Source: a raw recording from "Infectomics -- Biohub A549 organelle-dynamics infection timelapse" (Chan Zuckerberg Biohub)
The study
The archive collects 3D timelapses of live A549 human lung adenocarcinoma cells carrying fluorescent organelle reporters, with or without flavivirus infection, filmed on the Mantis label-free and light-sheet microscope. With this marker, 8 uninfected fields (wells B1, B3) and 8 dengue virus fields (MOI 5; wells B2, C2) were filmed.

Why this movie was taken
It is one uninfected control field, well B3, for comparison with the dengue wells; no virus or vehicle was added. It was not chosen for what it shows and may be uneventful. Top: fluorescence, green = G3BP1 (cytosolic; gathers in stress granules), magenta = mCherry viral infection sensor. From general knowledge, such sensors are anchored in the endoplasmic reticulum and move into the nucleus when cut by the viral protease. Bottom: label-free phase of the same field, one plane. 0.177 µm per pixel; 125 frames, 10 min apart, 4.5 to 25.17 h after the other wells were infected. The fluorescence projection may not span the whole cell depth; gamma is 0.7, contrast is fixed and bright parts can saturate. Bleaching, drift and focus are uncorrected. Fields of one well can overlap.

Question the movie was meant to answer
Without virus, how do G3BP1 and sensor distribution, cell shape and cell number behave over about 21 h?

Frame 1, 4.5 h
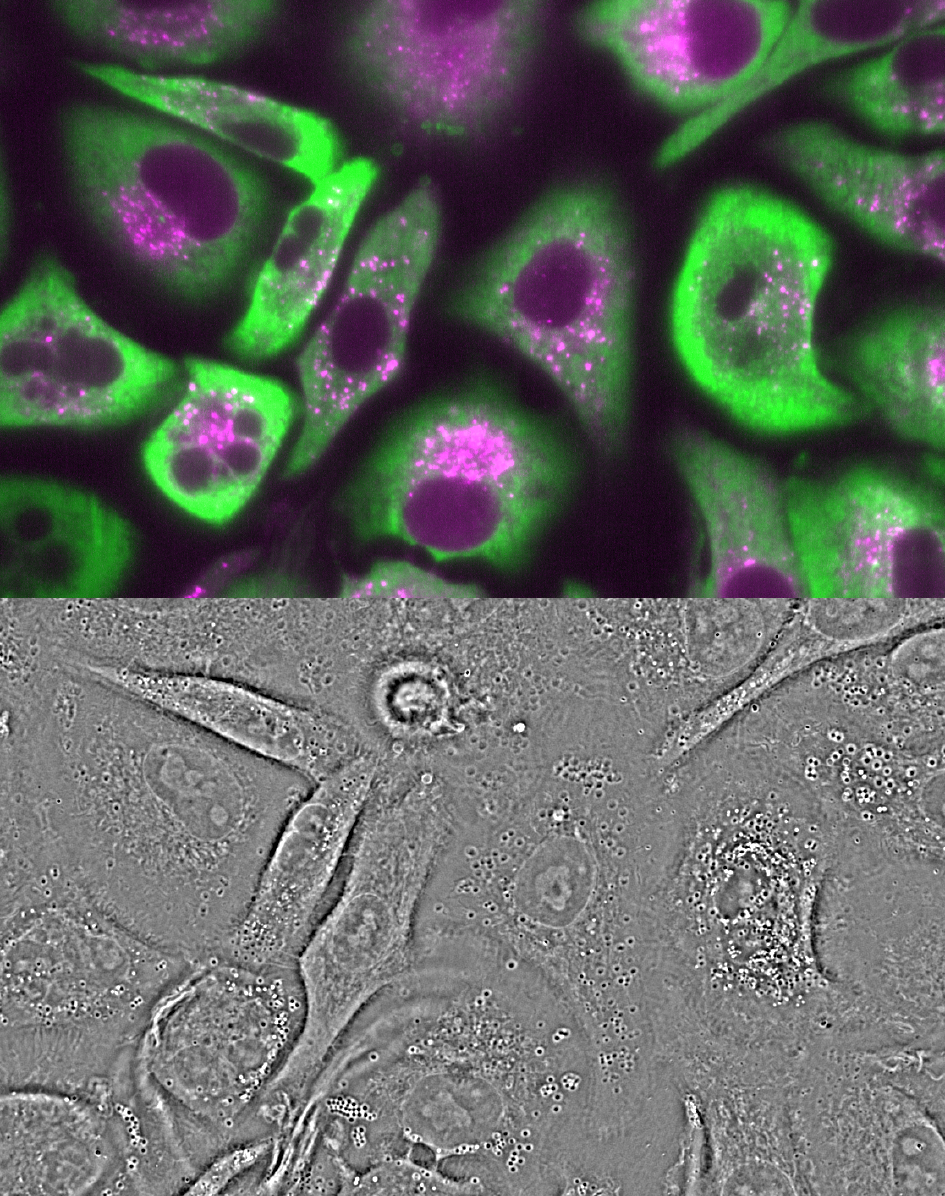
These A549 cells are in an unstressed baseline state: G3BP1 is spread smoothly through the cytosol and largely excluded from nuclei, with no stress granules visible. G3BP1 is an RNA-binding protein. When translation initiation stalls, it binds the mRNA released from ribosomes and condenses with it into granules; while translation runs, it stays dispersed, as here. Its level varies several-fold between neighbours, probably reflecting differences in reporter expression and cell thickness, since the brightest cells tend to be compact and the dimmer ones spread.

The viral sensor should be held at the ER until a flavivirus protease cuts it. Here much of its mCherry sits in puncta beside the nucleus or scattered through the cytoplasm, which are probably lysosomes or related compartments, because mCherry survives acid and degradation. Many nuclei also carry a dim, even signal. With no virus present, this sets a background against which dengue-driven nuclear entry must be judged.

Phase shows flat, adherent cells with clear nucleoli and many vesicles or lipid droplets. Some cells have several nuclei or a lobed one, common in this aneuploid cancer line. One refractile, rounded body with ragged edges may be a dying cell or its remains. The control now tests whether growth and imaging alone disturb this state.

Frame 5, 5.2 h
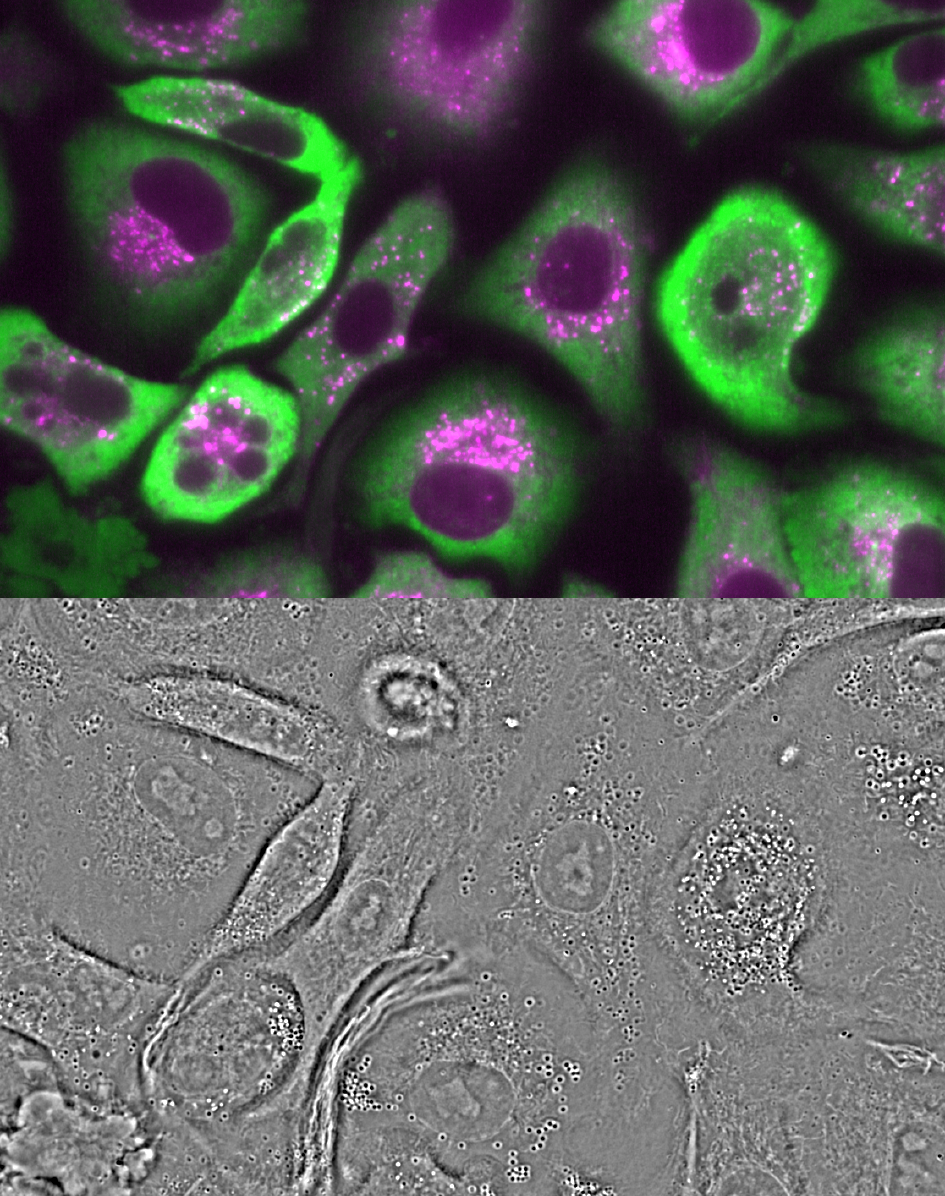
One cell at the corner of the field has rounded up and is now blebbing violently, either leaving mitosis or starting to die. At 4.5 h it was compact but still excluded G3BP1 from round nuclear regions; ten minutes later it was a smooth sphere with G3BP1 throughout, so its nuclear barrier had probably opened. It held that shape until about 5.0 h, when a ragged G3BP1-filled protrusion appeared beside it, and by 5.2 h lobes covered its surface. Envelope breakdown, rounding and then blebbing within 40 min would fit a cell passing quickly through mitosis, because the actomyosin cortex also blebs as cells divide. Apoptosis could look the same, since caspases permeabilise nuclear pores and activate ROCK, whose contraction squeezes out blebs. No condensed chromosomes or furrow can be made out, so the blebs alone cannot decide between them.

The other cells stay healthy and motile: two spindle-shaped cells withdraw their thin tails, and the rounded cell's neighbour extends toward it. Their G3BP1 remains granule-free and the sensor stays punctate, so nothing suggests a stress response.

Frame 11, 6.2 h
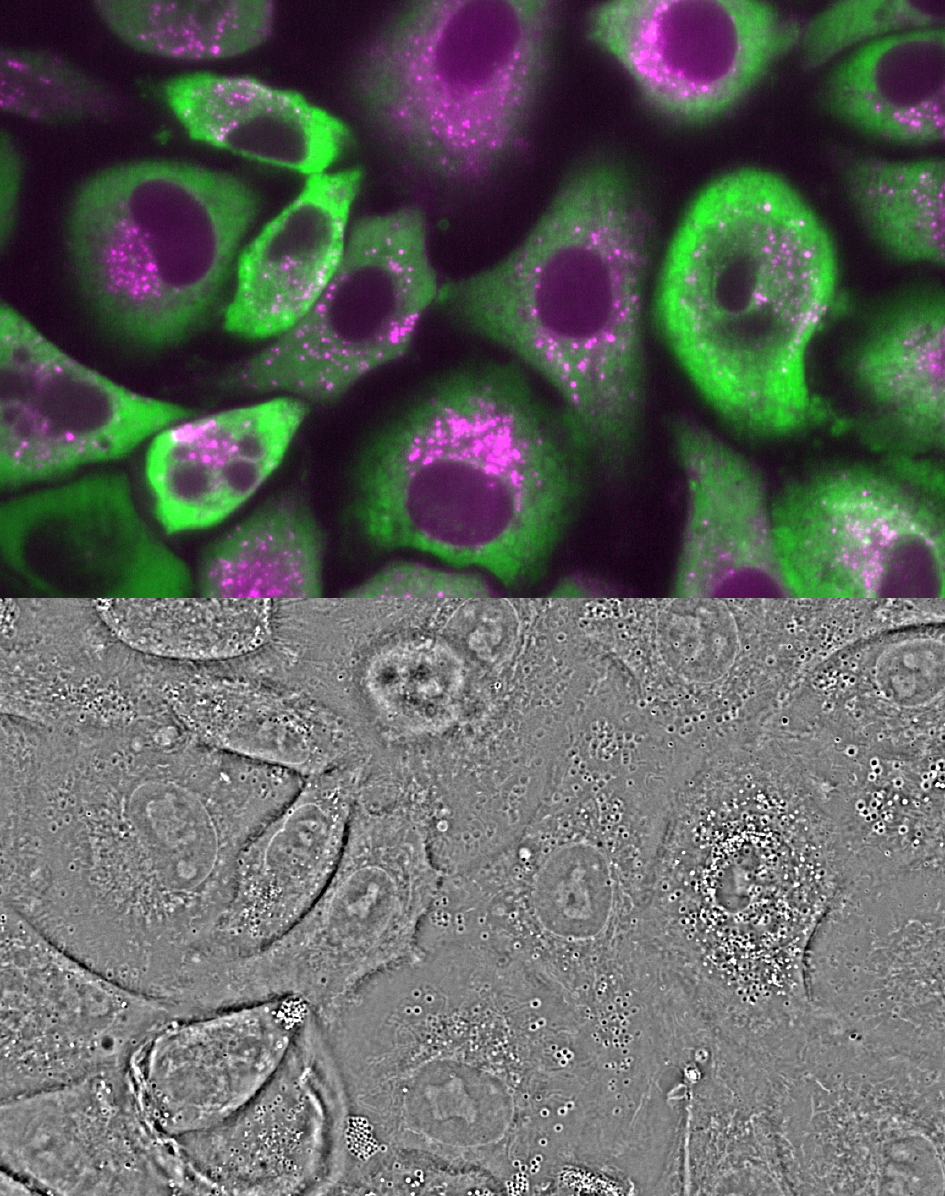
The corner cell has survived, which favours mitosis over death: rounding, G3BP1 mixing and violent blebbing fit a cell passing through mitosis and leaving it. By 5.3 h its ragged lobes had given way to a smoother outline, and over the next hour it flattened and spread. G3BP1 became excluded again from a central region, first faint at 5.5 h and clearer by 6.2 h, as expected when a nuclear envelope reforms and restores the barrier. In other cells, cortical actomyosin blebs during anaphase and cytokinesis, then relaxes as adhesions re-form. Only one spreading cell is clear here; a sister may lie outside the field, so a completed division is not proven.

Neighbours keep migrating: the puncta-rich spindle cell pulls in its long tail by 5.5 h, then broadens and re-extends, while the multinucleate cell tapers from an oval. G3BP1 stays diffuse and the sensor punctate, so this remodelling proceeds without visible stress granules.

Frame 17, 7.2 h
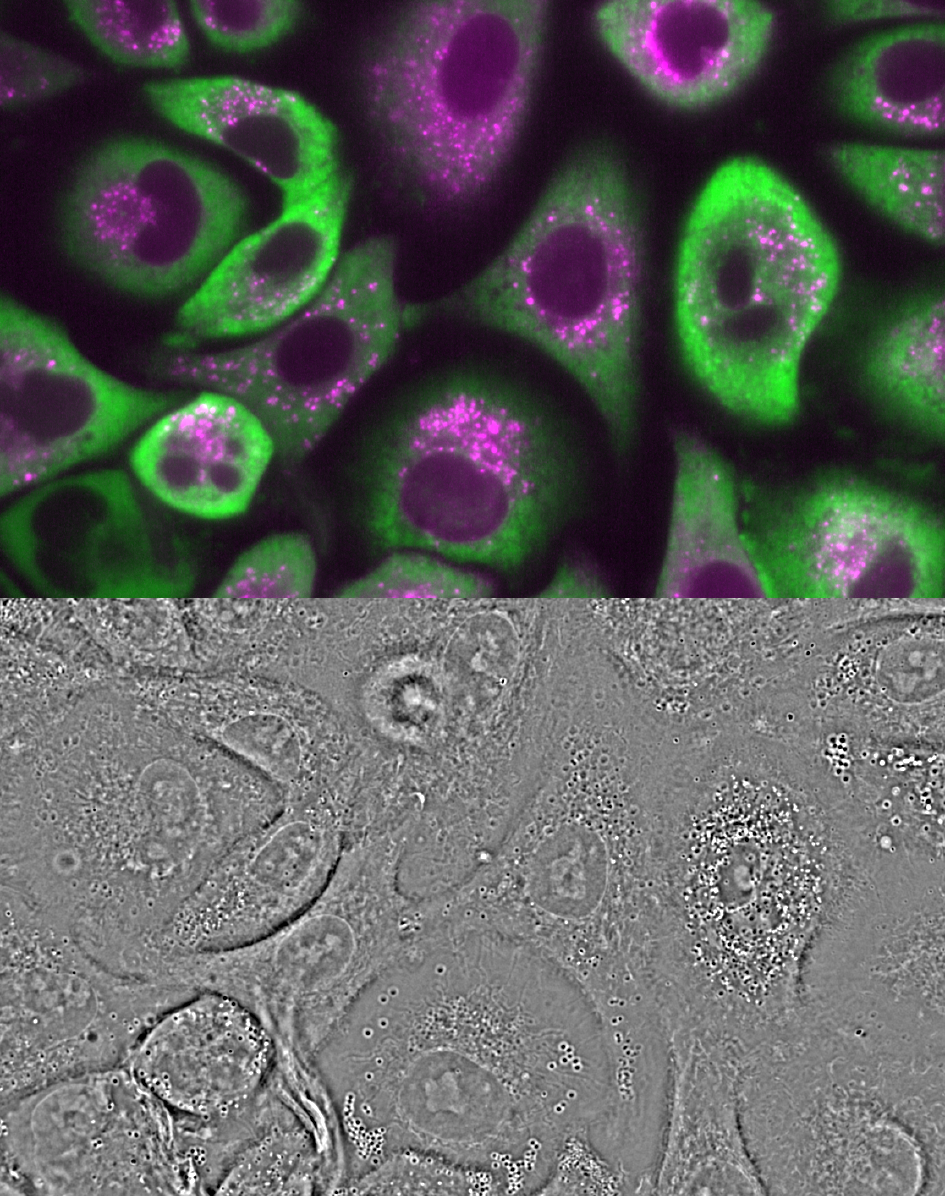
A cell at the upper edge of the field has probably divided, giving cleaner evidence of proliferation than the corner cell did. At 6.2 h it was domed, ringed by radial fibres in phase, and showed no clear region free of G3BP1, as expected when the nuclear envelope has broken down. By 6.7 h two rounded cells stood side by side, and by 7.2 h they had separated and flattened, each carrying G3BP1. The fibres are probably retraction fibres, which keep a mitotic cell anchored and guide respreading. The field edge hides their chromosomes and part of their outlines.

The compact cell with several nuclear lobes steadily withdraws its pointed end and rounds up. Its lobes still exclude G3BP1, so the nuclear barrier holds; it could be approaching mitosis or simply losing adhesion. The two G3BP1-rich spindle cells broaden their contact. Throughout, G3BP1 forms no granules and the sensor shows no new nuclear accumulation.

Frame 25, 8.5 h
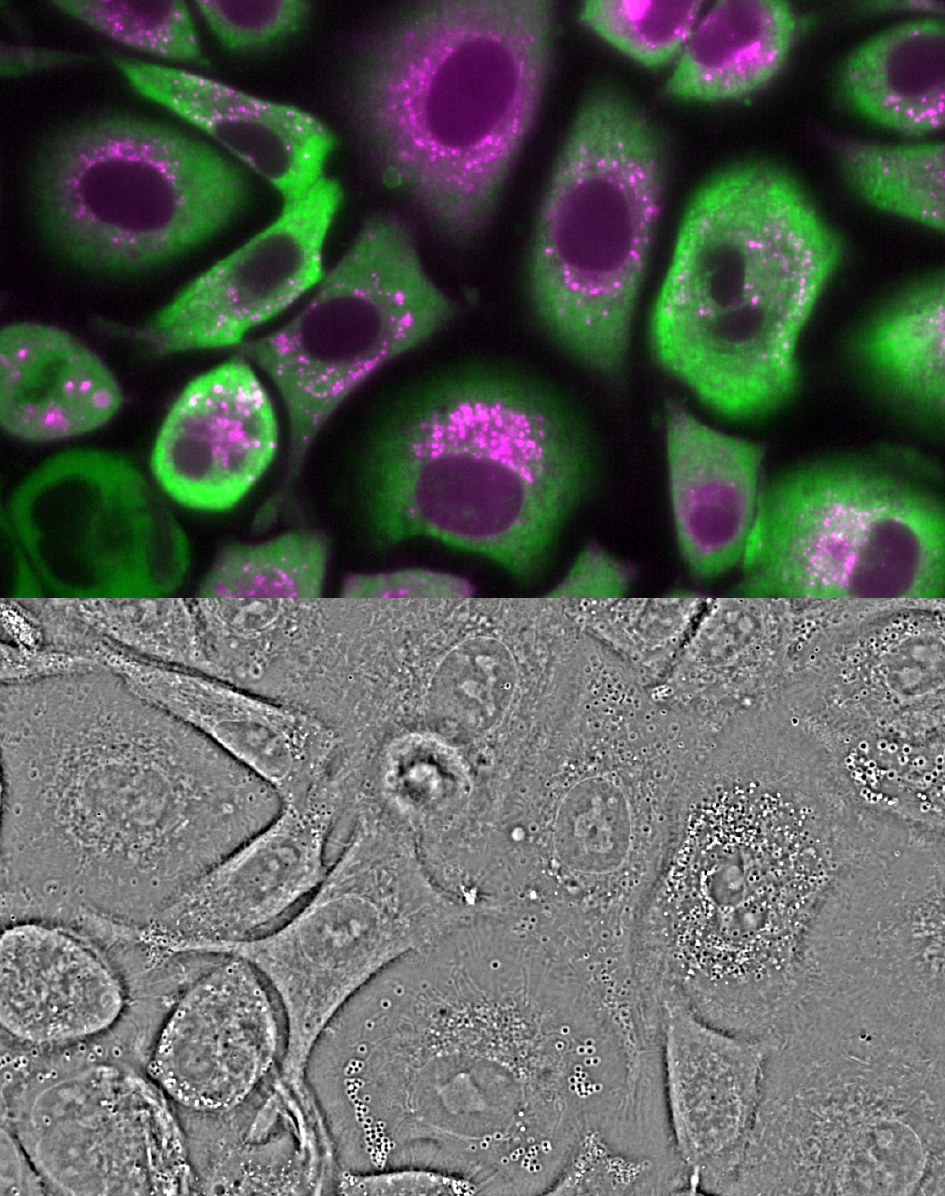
Proliferation continues: a second cell at the upper edge, the one with strong perinuclear mCherry, passes through mitosis. It still had a G3BP1-free nucleus at 7.2 h, rounded up on retraction fibres by 7.3 h, was two round cells by 7.7 h, and its daughters flattened against each other by 8.5 h. A third division happens at the lower edge. A tall cell draws in from 7.8 h, and at 8.2 h it holds a thin G3BP1-poor bar, probably chromosomes. By 8.3 h an in-field daughter already excludes G3BP1 from a small nucleus that carries even mCherry.

That nucleus grows from about 34 to 51 square micrometres by 8.5 h while its mCherry brightens by about a fifth. A pool diluted into a growing nucleus should dim, so soluble sensor or fragments are probably being imported as the nucleus reforms. The upper-edge daughters' nuclei also carry mCherry, so recent division could mimic a positive signal without virus.

The G3BP1-rich cell at the opposite side of the field withdrew its long process after 8.0 h and is now domed. G3BP1 has entered its former nuclear area except for an irregular dark patch, probably condensed chromosomes, suggesting mitotic entry. The compact multilobed cell instead shrank by 7.7 h, then re-expanded with its lobes still excluding G3BP1, which weakens the mitosis reading for it. No stress granules appear.

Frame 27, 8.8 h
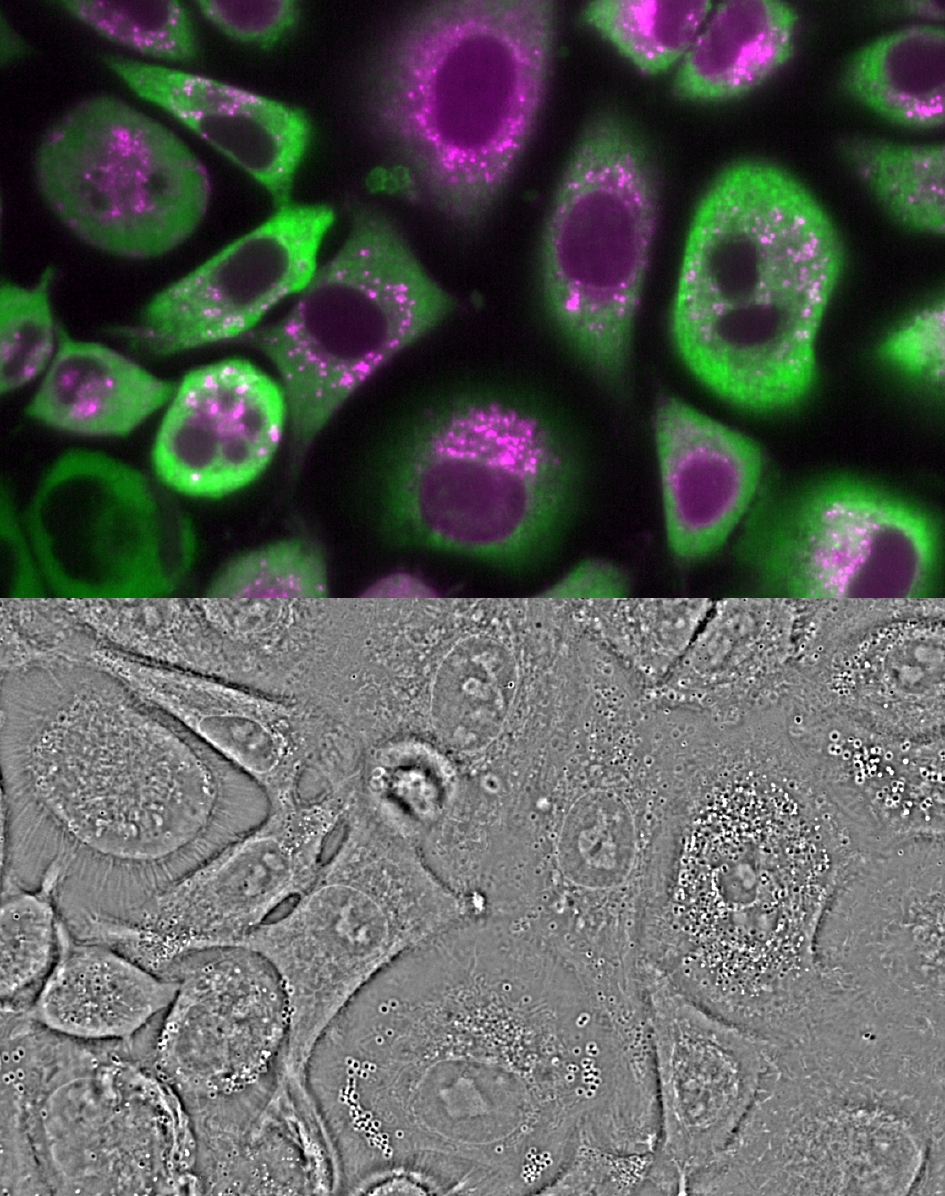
The domed cell at the field's left side was indeed in mitosis and has now divided. Its irregular G3BP1-free patch at 8.5 h became a curved strip in a two-lobed body by 8.7 h, consistent with anaphase and furrowing. By 8.8 h two daughters are re-extending points. Each again has a central region of low G3BP1, so nuclear barriers are probably reforming. mCherry puncta overlap these regions, so projection could be mistaken for nuclear sensor here.

Above it, a broad, flat cell entered mitosis between 8.7 and 8.8 h: it kept a clear nucleus until 8.7 h, then rounded up, leaving radial retraction fibres. G3BP1 now enters most of its former nuclear area and its perinuclear puncta have moved inward, as expected once the envelope opens; small dark patches may be chromosomes. Adhesion loss and envelope breakdown thus fell within one 10-min interval.

The spindle pair's contact narrows, and the multilobed cell still excludes G3BP1 from its lobes. No stress granules appear.

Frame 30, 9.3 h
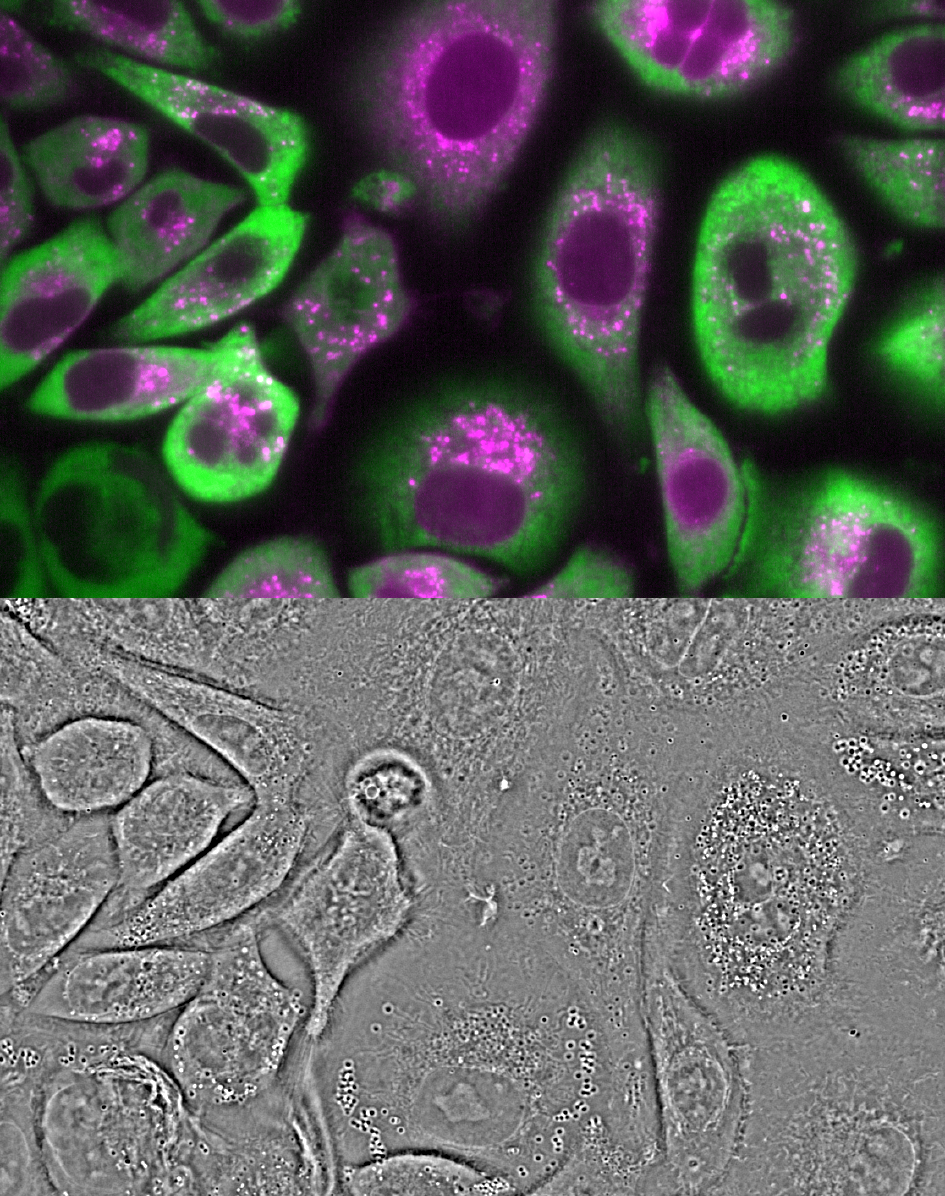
The broad, flat cell completes mitosis, confirming its earlier entry. By 9.0 h it was a sphere with a dark, G3BP1-poor band, probably the metaphase plate, between two groups of mCherry puncta. Those puncta probably cluster toward the spindle poles, which would help share lysosomes between daughters. By 9.2 h a furrow had pinched the blebbing cell; by 9.3 h two polygonal daughters each excluded G3BP1 from a small nucleus, so barriers recover within about 10 min of furrowing.

The polygonal cell beside the spindle pair probably enters mitosis next: its nucleus was clear at 9.2 h, but by 9.3 h it has contracted, leaving thin tails, and G3BP1 fills most of the nuclear area. Early death remains possible.

The earlier left-side daughters enlarge, and their puncta now lie beside clear nuclei, supporting projection as the cause of the apparent overlap. The upper-edge daughters close their gap; a boundary persists, so fusion is not shown. G3BP1 still forms no stress granules.

